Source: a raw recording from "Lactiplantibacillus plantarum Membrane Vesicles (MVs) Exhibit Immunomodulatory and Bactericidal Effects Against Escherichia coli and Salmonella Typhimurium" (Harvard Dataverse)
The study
The authors isolate membrane vesicles from a rat-colon strain of the bacterium Lactiplantibacillus plantarum, grown alone or after co-culture with E. coli or Salmonella Typhimurium, and study the vesicles' properties.

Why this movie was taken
Such videos are used to size and count suspended particles in a NanoSight NS300. Vesicles were pelleted from filtered culture supernatant, resuspended in PBS, stored at -80 C and filtered at 0.22 µm; there are no cells. The condition is uncertain: the same footage was deposited as both grown-alone and E. coli co-culture, so it is not a control. Single grey panel, no label; grey is inferred to be scattered laser light. Particles are below optical resolution: spot width, rings and saturated glare are optical effects, not size or shape, and scattering cannot tell vesicles from other particles. 239 frames, about 0.04 s apart, 0 to about 9.9 s (playback clock; real time inferred). Pixel scale, dilution, camera settings, temperature and pump flow are unknown; spot counts and brightness cannot be compared between movies. No stimulus is recorded. Compressed video, with padding frames and a looped last frame removed, cropped, shrunk, and an estimated horizontal stretch undone.

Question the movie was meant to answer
What sizes and numbers of particles are in the suspension, judged from how the individual spots move?

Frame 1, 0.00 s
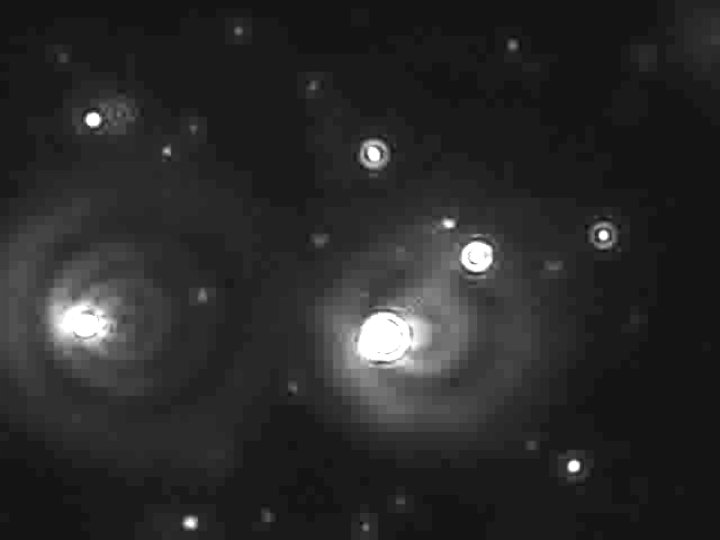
The suspension holds nanoparticles recovered from *Lactiplantibacillus plantarum* culture, probably including membrane vesicles, drifting free in PBS with no cells present. In other Gram-positive bacteria, cytoplasmic membrane bulges through holes that enzymes open in the thick peptidoglycan wall and is released as vesicles, as shown in Bacillus subtilis (PMC5589764). Vesicles can carry proteins, lipids and nucleic acids to other bacteria or host cells. Once purified, they have no motor: water molecules strike them unevenly and they diffuse, small ones faster than large ones. The experiment uses that random walk, after subtracting any shared drift, to estimate each particle's hydrodynamic size and to count particles.

At this instant the population is sparse and its scattering is very uneven. Many faint points lie well apart among a handful of bright ones, and two scatterers saturate with broad halos. Scattering rises steeply with size and also depends on refractive index (PMC3280380), so the strongest are probably larger particles, perhaps vesicle clumps that passed or re-formed after filtration, protein aggregates or debris; their glare could hide weak neighbours. Faint points may be small vesicles or particles out of focus. A single frame shows no motion, so sizes remain open, as does whether E. coli was present during culture.

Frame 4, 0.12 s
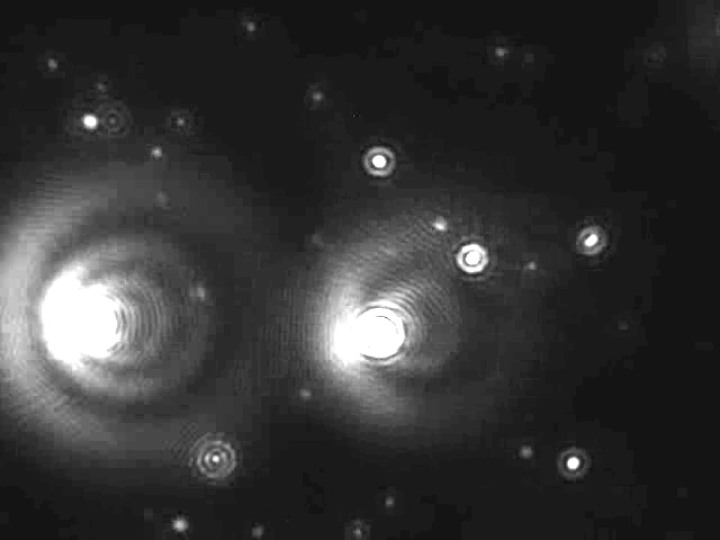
The nanoparticles are now visibly diffusing. Water molecules kick each one independently, so within a tenth of a second neighbours part ways: near the upper edge one faint particle shifts one way and another the opposite way. A modest majority step in the same general direction, left and down, which hints at weak shared drift that must be subtracted, though so few steps cannot establish it.

Several faint particles travel farther than most strong scatterers; one strong particle barely moves. That is what Stokes-Einstein diffusion predicts if the faint ones are smaller, but it is not strict, and three steps per particle are too few to give sizes.

A ringed particle flashes up beside the left saturated scatterer within two frames. That is abrupt for slow diffusion into focus, so turning or interference may contribute, and the first frames are coarsely compressed. The left scatterer's own glare dims, then flares: perhaps an irregular clump turning in the beam or moving axially. Neither shows vesicles forming or growing.

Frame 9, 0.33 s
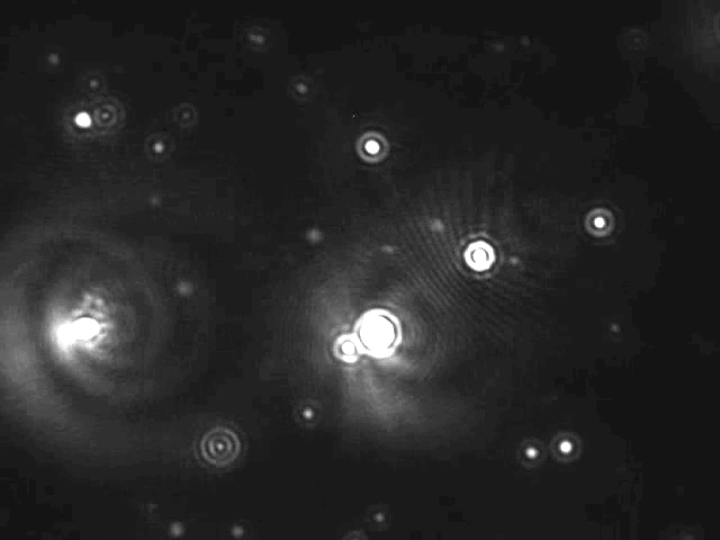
Brownian motion still dominates: over 0.2 s neighbours wander in different directions and any shared drift is small beside that scatter. Three strong scatterers, two on the right and one near upper centre, now travel as far as many faint particles, weakening my earlier link between brightness and slowness. The core of the central saturated scatterer moves less, but a few steps cannot show that it is large.

The two saturated scatterers flare at different moments, so the laser alone is unlikely to be responsible. As the left one dims, its glare breaks into speckle, which supports an irregular object with several scattering centres, perhaps clumped vesicles or debris, turning in the beam. As the central glare shrinks, a second scatterer appears beside it; it was probably hidden there, and the two may be attached or merely overlapping. This is not evidence of budding.

The ringed particle below left blinks out and returns more than once, so rotation, interference or compression explains it better than axial movement. Blinking like this would break tracks and bias counts.

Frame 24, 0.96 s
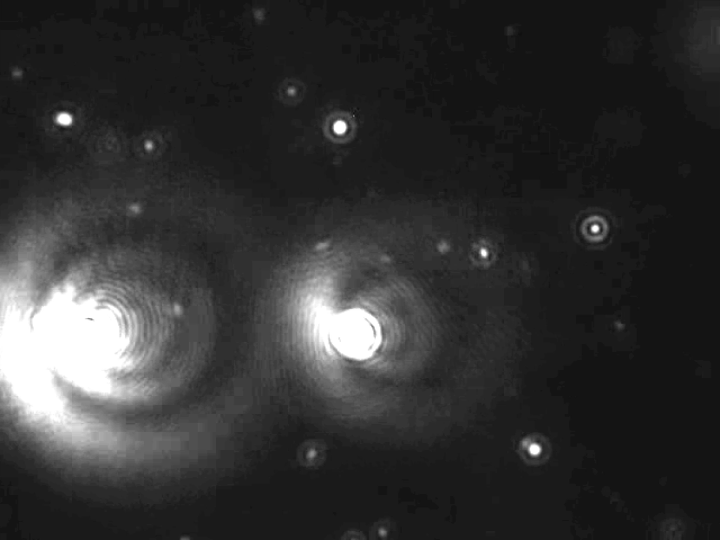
Diffusion has now run long enough to carry neighbours well apart. The ringed particle beside the upper-left strong scatterer fades, perhaps by moving in depth. Other particles blink far faster. The strong scatterer upper right of the central one dims and regains saturation more than once before ending as a point, and the ringed particle below left shows only in isolated flashes, at 0.58 and 0.87 s among others. Slow axial diffusion should not switch a particle off and on in single frames, so turning or interference fits both better.

Brightness remains a poor guide to mobility for single particles. The upper-centre strong scatterer outruns most faint ones, and the central saturated one moves toward its left saturated neighbour, whose core barely shifts. Shared drift is leftward but still smaller than the spread.

Near the left core, a small scatterer emerges from the glare and moves away before a larger flare hides it: probably an independent particle, possibly one loosened from a clump. At lower right, two particles come to overlap in projection, which does not show vesicle fusion but could make tracking swap or merge them.

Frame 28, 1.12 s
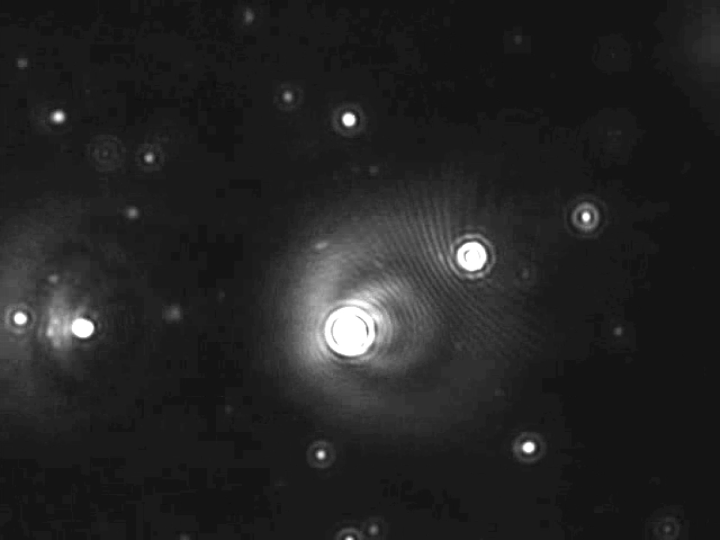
The nanoparticles keep diffusing independently: over 0.16 s the upper-centre strong scatterer moves right while the one at far right moves left, so shared drift remains minor.

Orientation is probably changing too. The left saturated scatterer collapses to a compact core in the last step, after smaller surges. An irregular clump of several hundred nanometres could plausibly turn this fast in water, whereas a much smaller one would tumble within a frame; this gives no measured size. The fading glare exposes a strong neighbour at its left and weaker points above it, probably hidden before rather than newly shed. They could be loose particles or parts of one aggregate.

The scatterer upper right of the central one saturates again within 0.04 s, and the ringed particle below left reappears for two frames. Recovery this quick again favours rotation or interference over escape from focus.

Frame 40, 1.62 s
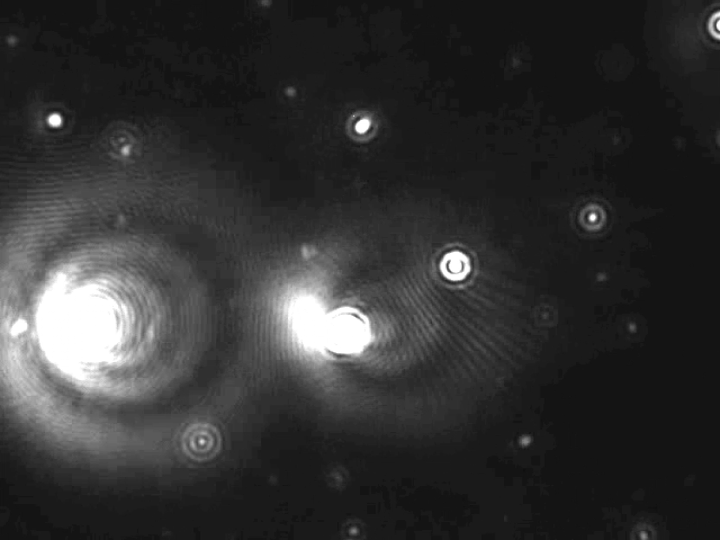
Brownian motion keeps mixing the nanoparticles, and shared drift remains small: over 0.5 s the upper-centre strong scatterer moves right while the scatterer upper right of the central one moves left.

At upper left, the ringed and faint particles converge until they overlap. They probably lie at different depths, so this is a crossing in projection rather than vesicle fusion. At lower right, a weak particle appears beside the strong one, then disappears as the strong one fades; if this is the pair that overlapped earlier, they had not fused.

The left saturated scatterer surges, falls compact and then flares hugely within the last 0.08 s, as a turning irregular clump could. The point above it moves away from the core and its left neighbour shifts in angle, so they are more likely loose particles than parts of one rigid aggregate. The scatterer upper right of the central one brightens and dims repeatedly while moving little, further favouring rotation or interference over axial escape. A bright ringed particle also enters at the upper right edge, so counts change without any vesicles being made.

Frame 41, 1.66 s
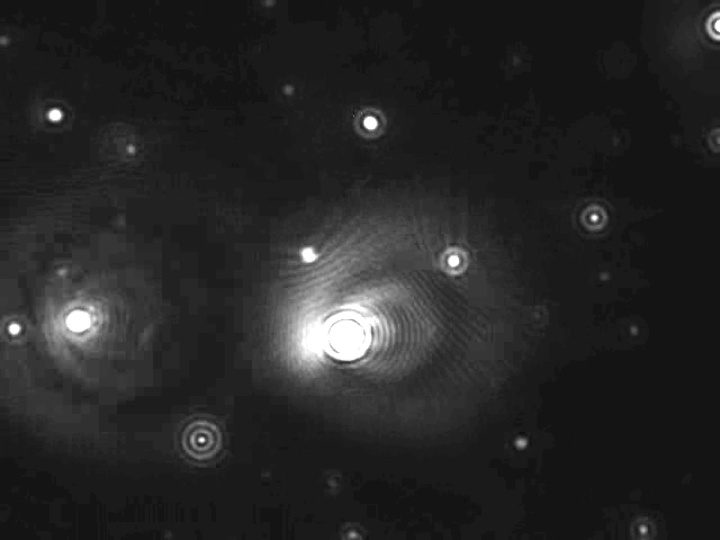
The suspension's strongest scatterers change their light output faster than they move, which again points to turning irregular particles. In 0.04 s the left saturated scatterer falls from its huge flare to a compact core in almost the same place. A clump this bright is probably too large to diffuse out of focus in one frame, but it could turn far enough to send its scattered light elsewhere.

Meanwhile, a dim particle above left of the central scatterer becomes bright where it was, while the one upper right of the central scatterer shrinks to a point. Opposite changes in the same frame again argue against laser fluctuation. The glare's collapse leaves the left neighbour and the point above the core distinct; both were there before, so neither was newly shed.

At upper left, the faint particle begins to move off the ringed one's centre, supporting a crossing rather than fusion. The small steps elsewhere remain mixed in direction, as in diffusion.

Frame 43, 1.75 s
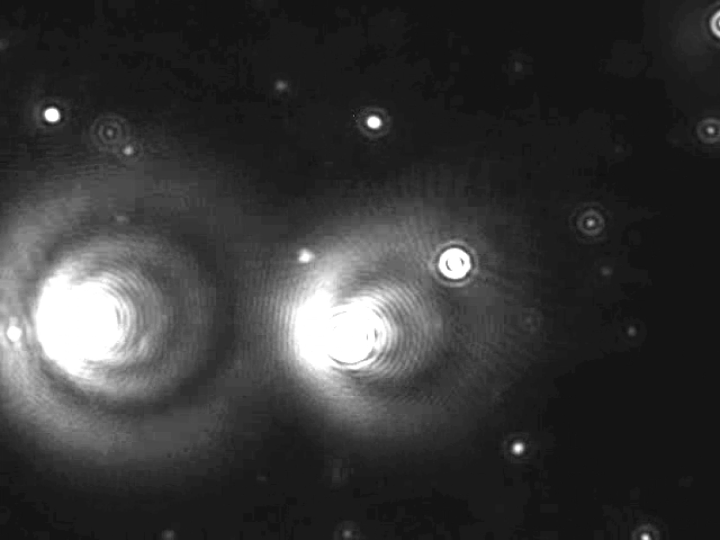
The suspended particles continue to diffuse, and the upper-left crossing now resolves. The ringed and faint particles have separated far enough to be distinguished, so they passed in projection and did not fuse. Steps remain mixed: the upper-centre strong scatterer moves right, while the faint particle to its left and the strong one at far right move left.

The left saturated scatterer flares again over two frames, hiding the point above its core, while its left neighbour stays visible through the halo. One step brightens the scatterer upper right of the central one as the central glare shrinks; the next reverses both. Such unsynchronised swings still fit irregular clumps turning, perhaps with interference between neighbours' light.

The ringed particle below left disappears within 0.04 s, leaving only faint mottling before that goes too. Gradual axial diffusion should not erase it so abruptly, so changing scattering or interference is likelier, though compression and the flare's halo may contribute. Its loss would break a track without any vesicle being destroyed.

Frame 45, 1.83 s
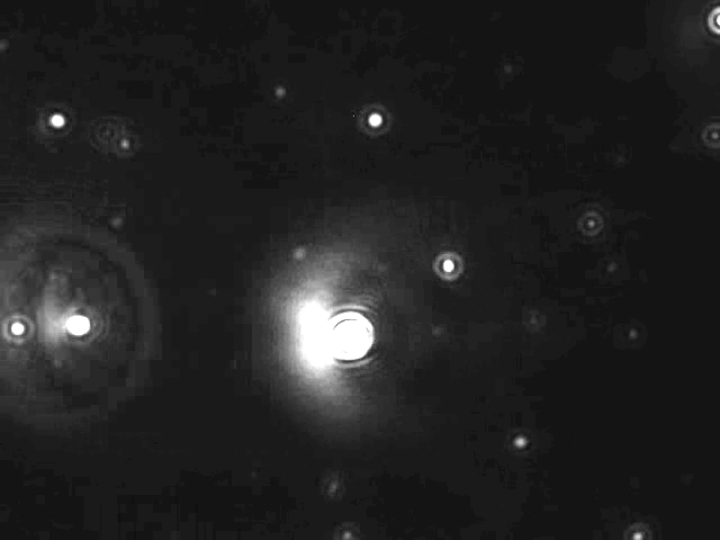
The nanoparticles keep diffusing without clear shared drift: the strong scatterer at upper left moves right and down, the one upper right of the central scatterer moves left, and the one at lower right moves up. The upper-left pair draws a little closer again, as random walkers can without binding.

The large scatterers still swing out of step. The central glare shrinks first while the left scatterer stays flared; the left one then collapses to a compact core within 0.04 s as the central glare partly recovers. Both neighbours of the central scatterer, above left and upper right, dim along with its first drop, so interference with its light may contribute. But neither recovers when its glare does, and one shared step could be chance, so independent turning remains likely.

The ringed particle below left flashes back for one frame and vanishes. Axial diffusion is unlikely to be that fast, so orientation-dependent scattering or interference remains likelier. A tracker could count such a particle more than once.

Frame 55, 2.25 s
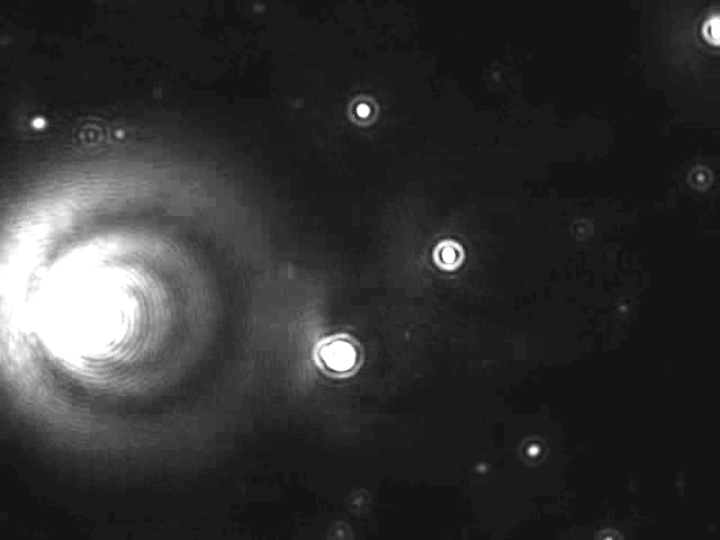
The nanoparticles keep diffusing. More end up left of where they began, but the lower-right strong scatterer moves right and the far-right ringed one takes a long downward path, so any shared drift remains within the random spread. The upper-left pair overlaps again, then separates farther than before, further evidence against binding or fusion. A weak particle appears left of the lower-right strong one and persists, probably having diffused into focus.

The left scatterer surges, collapses and then flares hugely while its core barely moves, still consistent with an irregular clump turning. Its left neighbour approaches and retreats before the glare hides it, which suggests a loose particle, though a turning aggregate could look similar.

Twice the central glare shrinks as the scatterer to its upper right brightens, with fringes spreading between them. Their light does interfere where it overlaps, but swings in opposite directions fit two particles turning independently better than one common cause.

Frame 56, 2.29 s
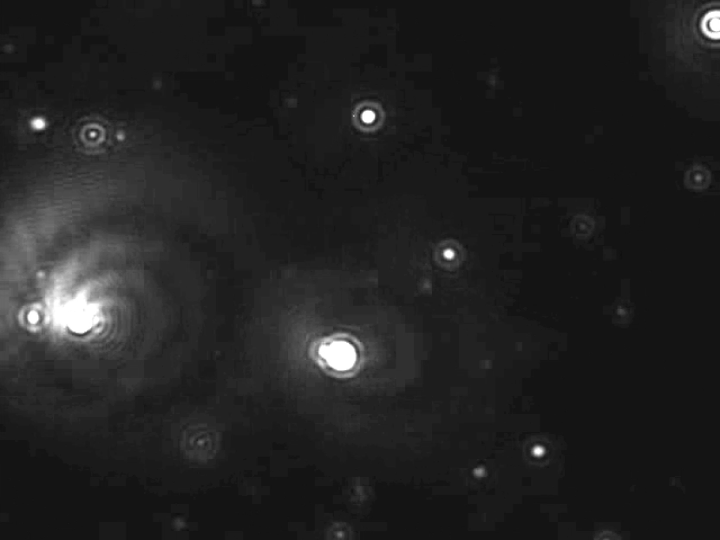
The strongest scatterer on the left again sends far less light toward the camera while staying almost in place. It falls from the huge flare to a compact core within 0.04 s, as an irregular clump turning in the beam could. Its left neighbour and the point above it were hidden and are now distinct, so neither was newly shed.

The ringed particle below left reappears as the flare subsides, and the upper-left ringed one brightens. Masking by the flare is a possible reason, but the lower particle was clearly visible during the equally large flare at 1.62 s, so its own orientation or changing interference is likelier. Such particles would still seem to come and go in a count.

Diffusion continues without clear shared drift: the upper-centre strong scatterer moves down and right, while the lower-right strong one and its weak companion step apart. The scatterer upper right of the central one dims to a point almost where it was, too abruptly for axial diffusion to be likely.

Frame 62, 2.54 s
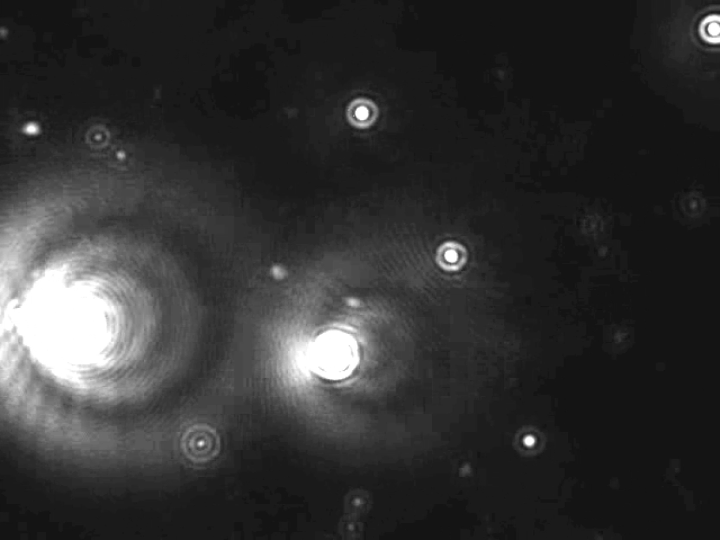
The nanoparticles keep diffusing through the buffer with no dominant shared drift. The strong scatterers at upper left, upper centre and lower right end farther left, as does the centre, but the upper-left ringed particle and the scatterer upper right of the central one end farther right. At the bottom, two ringed particles draw together without merging. Random walks can bring particles this close without attraction or fusion.

The large left scatterer flares, eases over three frames, then surges, with its neighbour hidden at each peak. This still fits an irregular clump turning. The ringed particle below it vanishes early in the flare, returns as it eases, but stays bright through the last surge. That again speaks against masking by glare; the particle's own orientation or changing interference probably controls its visibility.

Two weak particles above the central scatterer become distinct, and the nearer one has moved down toward it. They were probably dim or slightly out of focus before, rather than shed.

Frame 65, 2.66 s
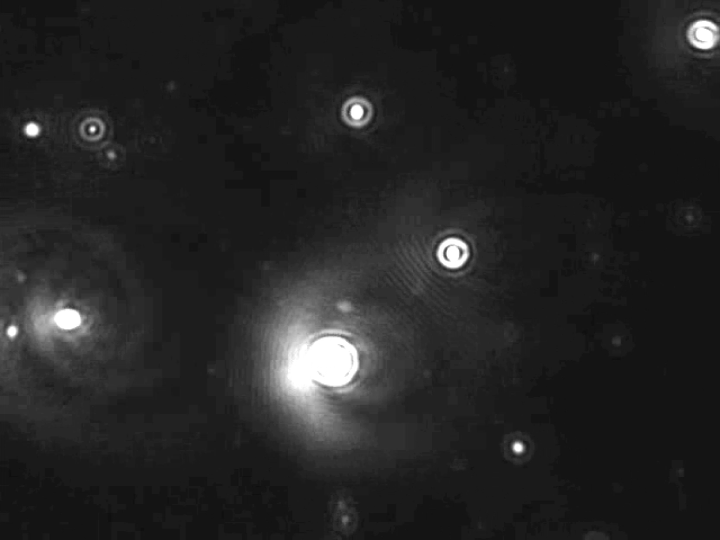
The nanoparticles are still diffusing, but with a leftward bias now. The strong particles at upper centre, upper right edge and lower right all shift left, as do the upper-left pair and the central core. The scatterer upper right of the central one hardly moves, and one faint upper-left particle goes right. Two earlier intervals leaned left too, so I probably dismissed shared drift too readily; slow flow or convection would need subtracting before sizing.

The large left scatterer stays flared until 2.62 s, then collapses to a compact core in one step, still consistent with a turning clump. The ringed particle below it disappears one frame before that collapse and does not return afterward, further evidence that its visibility is not set simply by that glare. The particle above left of the central scatterer likewise drops out within 0.04 s; only a faint spot lies nearby at the end. Such dropouts fit changing orientation or interference, perhaps exaggerated by compression, and do not show vesicles bursting.

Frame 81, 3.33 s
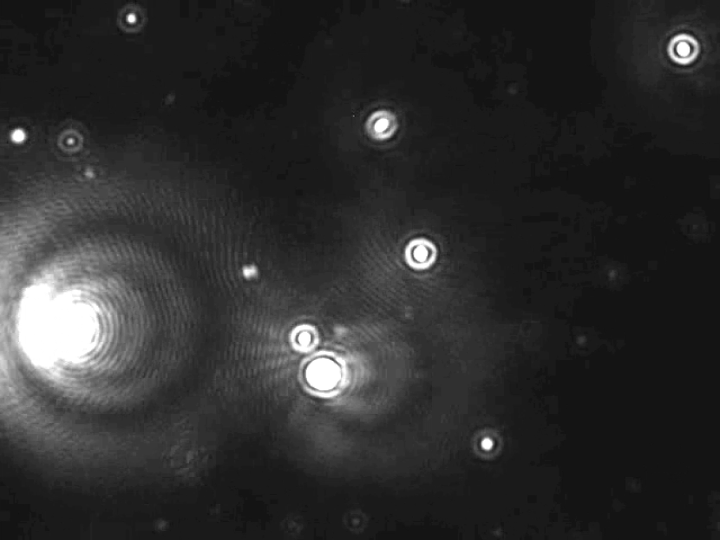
The nanoparticles keep diffusing on top of what is probably a slow shared drift. The three upper-left particles, the upper-right and lower-right strong ones, the scatterer upper right of the central one and the central core all end farther left, most of them also lower. The upper-centre strong scatterer wanders right, showing that random kicks still matter individually. A new particle enters over the top edge by 3.20 s and continues downward: exchange with surrounding fluid, not vesicle production.

At the central scatterer, a ringed neighbour emerges against its upper-left side by 2.99 s and stands clear by 3.33 s. It was probably hidden in the glare, possibly since early on; a loose particle diffusing away fits best, though detachment from a clump is possible and budding is not supported.

The particle above left that I said dropped out persists, brightening and dimming repeatedly. The ringed one below left is visible from 2.79 to 2.99 s, vanishes while the large left scatterer is compact, then returns faintly by 3.16 s. Masking by that flare cannot explain this loss.

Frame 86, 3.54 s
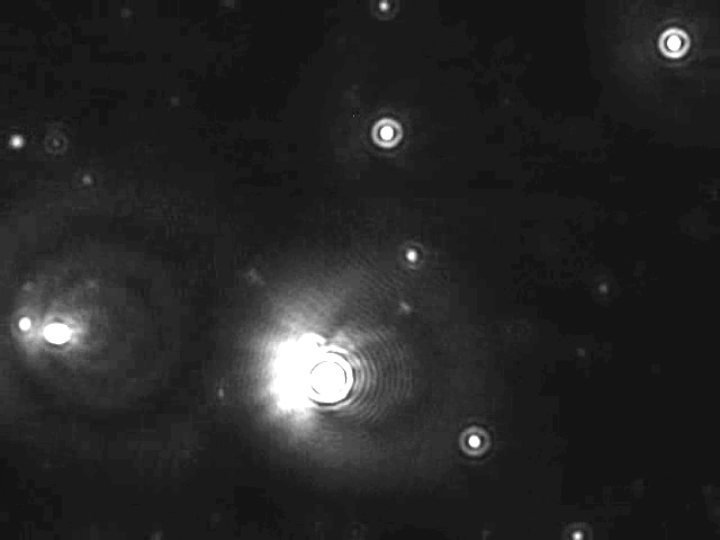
Thermal motion still carries the nanoparticles apart, and over only 0.2 s single paths hide the shared drift, though averaged over the particles it still points left and down. The upper-right and lower-right strong particles and the upper-left ringed one move left, while the upper-centre strong scatterer and central core move right. New particles enter over the top and bottom edges, again fluid exchange rather than vesicle production.

The large scatterers still swing separately: the left one collapses by 3.41 s and stays fairly compact, while central glare builds unevenly to 3.54 s, as turning clumps could. The left one's neighbour moves away from its core while both are distinct, supporting a loose particle. The central ringed neighbour comes close to its core again before the glare swallows it. A random walk allows that, but a flexible attachment is not excluded.

The ringed particle below left flashes strongly only at 3.49 s, and the scatterer upper right of the central one dims in the last step, so single-frame brightness remains a poor size cue.

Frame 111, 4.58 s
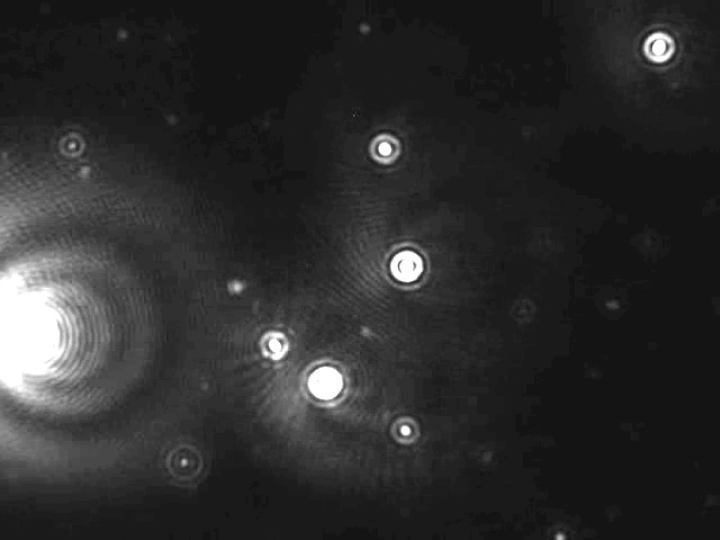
The nanoparticles are again diffusing over a probable slow flow, now clearer over a full second: most visible strong particles, including both large scatterers, end farther left, and several end lower. The upper-left ringed particle goes right, so random kicks still matter. The lower-right strong particle travels left by several times the shift of most other strong ones. Its separate steps are no longer than those of the upper-centre one, so this does not show that it is smaller; it may sit at a depth where flow is faster, or chance may add to the drift.

The central scatterer's ringed neighbour separates from it. The pair nearly touch at 3.70 s, stand clearly apart by 4.08 s and keep a wide, slightly growing gap to 4.58 s. A loose particle is therefore likelier than one on a flexible attachment, though loosening from a clump is not excluded.

The strong upper-left particle crosses the left edge, while the one that entered at the top continues downward. Flow and diffusion can thus change the count without any vesicle forming or bursting. The left scatterer becomes compact by 4.24 s, then surges hugely, as a turning clump could.

